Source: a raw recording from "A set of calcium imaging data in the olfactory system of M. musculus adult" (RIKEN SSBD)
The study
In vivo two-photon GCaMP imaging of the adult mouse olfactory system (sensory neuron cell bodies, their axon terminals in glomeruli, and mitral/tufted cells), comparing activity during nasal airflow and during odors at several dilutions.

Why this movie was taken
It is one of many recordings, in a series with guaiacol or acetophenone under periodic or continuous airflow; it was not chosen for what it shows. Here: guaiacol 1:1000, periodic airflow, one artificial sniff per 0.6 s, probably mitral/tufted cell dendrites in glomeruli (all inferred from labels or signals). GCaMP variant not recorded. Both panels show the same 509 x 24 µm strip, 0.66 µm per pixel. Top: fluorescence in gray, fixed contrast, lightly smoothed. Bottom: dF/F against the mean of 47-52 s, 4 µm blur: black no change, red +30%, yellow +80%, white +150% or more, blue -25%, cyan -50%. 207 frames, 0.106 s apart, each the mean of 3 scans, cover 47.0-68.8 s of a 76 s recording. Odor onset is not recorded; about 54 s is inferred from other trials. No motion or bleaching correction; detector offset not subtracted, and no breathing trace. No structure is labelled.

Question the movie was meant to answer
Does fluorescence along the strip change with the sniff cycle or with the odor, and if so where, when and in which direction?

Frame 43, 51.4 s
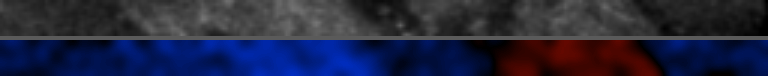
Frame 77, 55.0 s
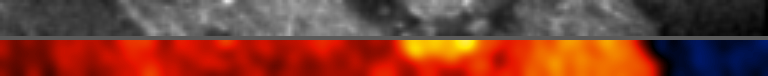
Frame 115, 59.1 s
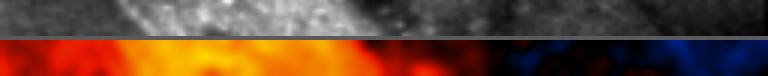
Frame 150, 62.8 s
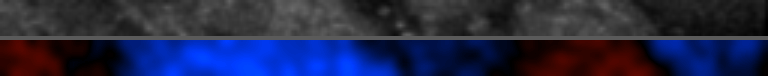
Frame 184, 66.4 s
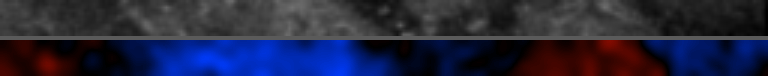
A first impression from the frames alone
Guaiacol advances one glomerular territory within the sniff while its neighbour keeps its airflow phase. Seen: the large territory's ten amplified bursts rise 0.06-0.08 s ahead of the airflow schedule, while the smaller territory, also enhanced, still peaks near the large one's trough. In the kymograph, post-odor troughs appear to fall back near the extrapolated pre-odor schedule, so the advance looks reversible. Known: stronger receptor input shortens mitral/tufted latency. Inference: odor and airflow inputs add within a glomerulus and shift its latency individually, so relative timing between glomeruli carries odor information on top of a fixed airflow order. A strongly enhanced first sniff in the smaller territory with no clear advance does not fit a simple rule that more drive means earlier firing.

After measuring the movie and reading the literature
Odor shifts sniff timing unequally between neighboring bulb patches
In all four trials with rhythmic airflow, odor made one patch of a mouse's olfactory bulb brighten more than twice as strongly on each sniff and about 0.065 s earlier, while the neighboring patch moved earlier by a smaller 0.02-0.05 s, and both returned to near their plain-air timing after the odor stopped.

The cause of this timing shift is untested: there is no valve trace, spike record or receptor-neuron signal, and a general rule linking shift to amplification failed. The shift itself is well measured.

Each artificial sniff of plain air brightens the large left territory and the smaller right one almost in antiphase, about 284 ms apart in a 600 ms cycle. In guaiacol the large territory's bursts grow 2.3-fold and move about 65 ms earlier; 8 of 8 bursts measured are early, against a pre-odor scatter of 4 ms. Rise, peak, fall and trough all move. Synthetic traces with the movie's averaging and a 2.3-fold amplitude change recovered true shifts to about 1 ms, or 2 ms by half-rise and saturating indicator, so averaging or the indicator did not produce it. Timing returns after a suppressed sniff and a small, late burst. A clock of 5.66 and not 5.65 frames would have hidden this.

The neighbor also leads, by about 20 ms, an amount sensitive to assumed light mixing. The first reader's puzzle, a strong first sniff without advance, is not borne out: it rises about 80 ms early in 2 of 2 guaiacol trials, though each is one coarsely sampled event.

The large territory advances more than its neighbor in 4 of 4 periodic trials: 65-68 against 18-46 ms. All are one field of view. Acetophenone advances the large territory as much as guaiacol, so its phase alone does not distinguish these odors.

In these two territories, larger amplification goes with larger advance (r=-0.94, 8 points), and the large territory's bigger odor bursts tend to be earlier, significantly in 2 of 4 trials. That suits the known effect of stronger drive: putative mitral cells advance by about 62 ms in a graded manner (PMC7378796). But over five regions gain does not predict shift (Spearman -0.13, n=20). The right edge leads 32-33 ms in guaiacol while weakening and 131-132 ms in acetophenone; the middle region lags 85-94 ms in guaiacol; the far left grows 1.8-1.9-fold there yet leads only 26-31 ms. After acetophenone the large territory stays 1.3-fold stronger with little advance. I therefore put stronger drive at about 50%, for the two territories only. A shared airflow change up to about 20 ms is not excluded, since the three clearly rhythmic regions all lead.

Phase coding on airflow is, by its title, the subject of the probable source, Iwata et al. 2017, which I could not open. What may remain new is the unequal, odor-dependent shifts not set by amplitude; the source may already show them.

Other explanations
1. Common airflow shift (valve or nasal flow) during odor: A, C and D are early in 12 of 12 region-trials, so a shared part up to about 20 ms is not excluded. It cannot explain the A-C difference (45-47 ms in guaiacol, 22-31 ms in acetophenone) or B's lag. About 35% as contributor, 10% as sole cause.
2. Earlier arrival of odor-driven than airflow-driven input, summed in each glomerulus (the reader's additive idea): about 35%, overlapping with stronger drive. A rough vector subtraction from a check implies an odor-component A-C lag near 319 ms in acetophenone versus 277-285 ms measured in continuous flow: an imperfect fit. Not testable without a valve trace.
3. Odor-specific inhibition changing phase: would suit D's and B's shifts. Untested; about 25%, overlapping.
4. Indicator nonlinearity, saturation, 3-scan averaging: simulated false shifts at most 6 ms and about 1 ms. Under 5%.
5. Light mixing: gap pixels go negative with A (slope -0.04 in guaiacol), so no sign of positive leakage; mixing could change C's guaiacol shift between -6 and -27 ms. It may distort far left and B, whose rhythms are weak or mixed. It does not explain A.
6. Wrong clock: a bias of about 20 ms, removed; null windows in A and C within -11 to +6 ms, D down to -31 ms late after acetophenone.
7. Mitral- versus tufted-dominated territories: fits C's small guaiacol shift, but C's first-sniff and acetophenone advances argue against a fixed class. About 10%.

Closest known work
Nearest opened: PMC7378796: anesthetized mouse whole-cell data; putative mitral cells advance spikes in a graded way with evoked rate (268.6 to 206.7 ms, about 62 ms), tufted cells do not; cites earlier papers for the same point and Iwata 2017. Same: direction, size, grading with response strength. Differs: single-cell spikes and natural breathing, not glomerular calcium under a fixed artificial airflow rhythm. Left as possibly new: unequal advances of neighboring territories in one field, and shifts (B, D) that do not follow amplitude; the probable source may already show these.
PMC6306510 (opened): concentration or fast sniffing shortens excitatory latency; for fast sniffing putative mitral -30 ms, tufted -8 ms. Same principle; no airflow phase per glomerulus.
PMC6597857 (opened): artificial inhalation, two-photon GCaMP of mitral/tufted cells; clean-air responses too rare to compare latencies.
PMC6325545 (opened): latency and amplitude vary with sniff duration.
PMC12236928, PMC10957668, PMC3610170, PMC8578712, PMC6986879 (key-word passages only): few or no relevant passages.

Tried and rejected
Nominal 5.66-frame clock: false late advance of about 20-30 ms; refitted. Saturation or broadening: whole wave moves, simulations give at most 6 ms. General gain-sets-latency rule: rejected over all regions, so the claim is narrowed to A and C. Leakage: tested by subtracting A from C. C's first-sniff half-rise in trial 147 (-222 ms): not used, the onset there is broad; its peak shift was -76 ms. A check stopped with an error after trial 147 C; rerun in a different form as a check. Reader's claim that C's strong first sniff lacks an advance: not confirmed.

